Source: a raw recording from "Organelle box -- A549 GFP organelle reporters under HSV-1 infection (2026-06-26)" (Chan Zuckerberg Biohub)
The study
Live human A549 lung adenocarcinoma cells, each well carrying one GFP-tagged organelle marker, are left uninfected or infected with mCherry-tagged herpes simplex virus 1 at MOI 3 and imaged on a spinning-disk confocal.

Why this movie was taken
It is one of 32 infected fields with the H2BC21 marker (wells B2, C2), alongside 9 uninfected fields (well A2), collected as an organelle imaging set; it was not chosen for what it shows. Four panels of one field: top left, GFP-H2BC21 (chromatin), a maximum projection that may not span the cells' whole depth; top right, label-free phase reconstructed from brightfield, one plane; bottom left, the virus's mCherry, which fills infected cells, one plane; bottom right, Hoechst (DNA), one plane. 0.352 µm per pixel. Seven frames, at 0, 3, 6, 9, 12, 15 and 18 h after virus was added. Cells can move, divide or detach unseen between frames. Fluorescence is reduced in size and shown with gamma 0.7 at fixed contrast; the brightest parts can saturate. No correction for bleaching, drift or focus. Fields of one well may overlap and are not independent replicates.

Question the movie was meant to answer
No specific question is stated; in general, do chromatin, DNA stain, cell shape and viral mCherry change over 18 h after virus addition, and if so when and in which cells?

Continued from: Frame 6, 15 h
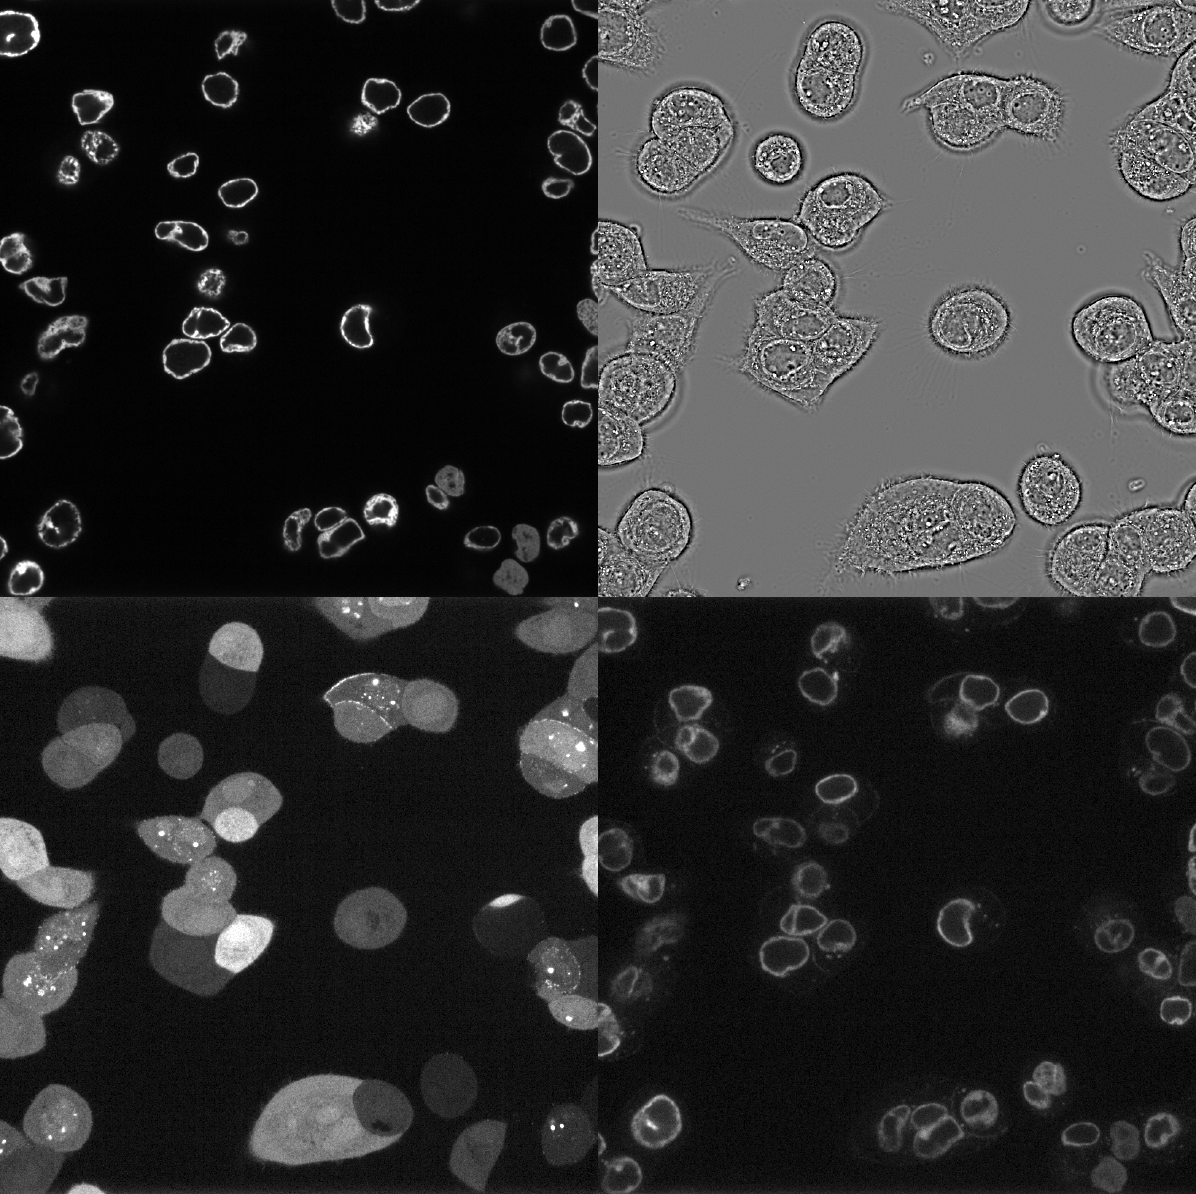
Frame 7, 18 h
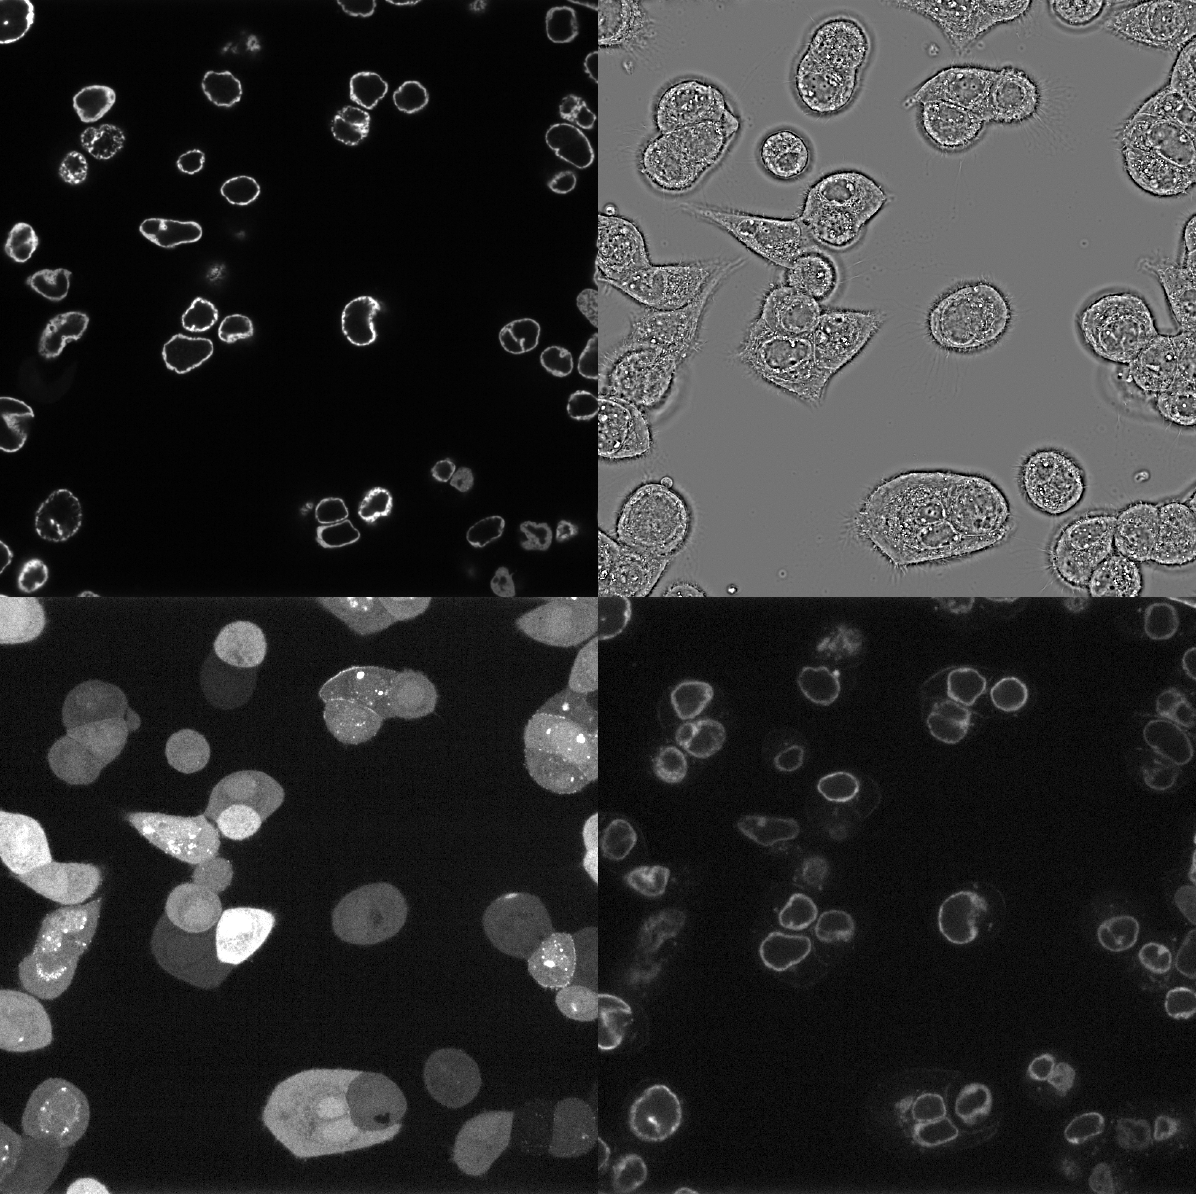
Infection is now catching the last cells, while chromatin displacement in the early ones is near its limit. In the lower-right island, one nucleus evenly textured at 15 h has opened irregular voids; at least two in the islands, one of them at the field's right edge, still look nearly ordinary. The rounded cell atop the right-hand island, already hollow-nucleated with weak mCherry, becomes clearly positive, another case of strong reporter lagging.

In the lower-left nucleus, the H2BC21 rim has become more beaded and the septum smaller, and several mCherry puncta now lie near the rim. Other HSV-1 work describes low-density gaps in marginal chromatin through which capsids can reach the envelope [PMC5378911], but neither beading nor these puncta alone can show egress. In the tapered cell above the central island the mCherry puncta brighten and cluster, probably viral assemblies or reporter aggregates.

The top pair's crumpled nucleus is now faint, scattered H2BC21 patches with mottled Hoechst; breakdown is possible, but so is movement out of depth. Its cell keeps mCherry, and most neighbours stay divided by sharp steps, so neither gross lysis nor widespread fusion is evident by 18 h. In the fused bottom cell two closely pressed hollow nuclei stay in view, while the third is reduced to remnants or has left the imaged depth.

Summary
HSV-1 delivers its genome to the nucleus, then, as known from other work, replicates its DNA in compartments that displace host chromatin. At 0 h these A549 nuclei had evenly textured H2BC21 and Hoechst and no visible mCherry. By 3 h mCherry was barely detectable in three cells, one nucleus had several large voids, and many cells had pulled in their lamellae. Nuclei with large voids low in both DNA and histone then rose from about 10 of 33 at 6 h to 18 at 9 h, 23 of 32 at 12 h and 26 of 28 at 18 h, with chromatin in a thin rim, probably around merged replication compartments. A few enlarged, but hollow nuclei overall were about as wide as nuclei at 0 h. Early nuclei then changed more slowly, while the lower-right island joined in between 9 and 18 h. mCherry rose unequally and gathered into puncta or along borders in some cells. Cells rounded, re-spread and rounded again, so shape followed infection only loosely. Two infected cells at the bottom probably fused between 9 and 12 h. By 18 h few ordinary nuclei remained; one nucleus in the top pair had become faint patches, yet its cell retained mCherry.

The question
The movie answers it largely. Chromatin, DNA stain, shape and mCherry all change. Retraction begins by 3 h; chromatin displacement is clear at 6 h and dominant from 9 h; mCherry is detectable at 3 h, widespread at 9 h and brighter through 18 h. Early cells lie at the lower left and upper left, in the center and near the top; the lower-right island follows at 9 to 18 h. Three uninfected fields show the contrast: no mCherry, essentially no hollow nuclei, and cells that spread into the gaps, with dividing cells in the two examined closely, whereas no mitosis is seen here. Retraction therefore goes with virus addition, within the limits of comparing different wells. Hoechst tracks H2BC21 spatially; much of its overall dimming also occurs without virus, so bleaching or dye loss contributes. Staggered onset fits other HSV-1 work, where mCherry onset differed by more than 3 h between cells at MOI 5 [PMC5671993]. Three-hour gaps blur onset times and cell identities.

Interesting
1. Chromatin displacement can run ahead of strong mCherry. A left-edge cell had a ring-shaped nucleus at 3 h with no detectable mCherry; the middle cell of the top cluster (9 h) and the small round cell near the upper-left cluster (12 h) were hollow while only weakly positive. Reporter may depend on later expression or slow maturation. Fairly sure of the lag in brightness, less of strict order; test with ICP8 staining, a replication inhibitor and frequent imaging.

2. The rounded knob atop the right-hand island holds two nuclei at 0 and 3 h, and faint mCherry covers the smaller one at 3 h. At 6 and 9 h that nucleus is gone from view and a bright thin crescent hugs the remaining dim cell; it shrinks to a cap by 15 h, when the dim cell's nucleus is opening voids, and that cell is clearly positive by 18 h. An infected cell squeezed against or around its neighbour would fit; transfer of virus is a guess. Moderately sure of the sequence; test with membrane-labelled z-stacks and mixed cell labels.

3. Two bottom cells of unequal mCherry, joined by a neck at 9 h, become one evenly bright body with at least three nuclei by 12 h and stay so through 18 h. Local fusion is the best reading, though wild-type HSV-1 rarely fuses cells [PMC5962101]; the dimmer cell may already have been multinucleate. Moderate confidence; test with mixed-colour cells, membrane dye and the strain's syncytial genotype.

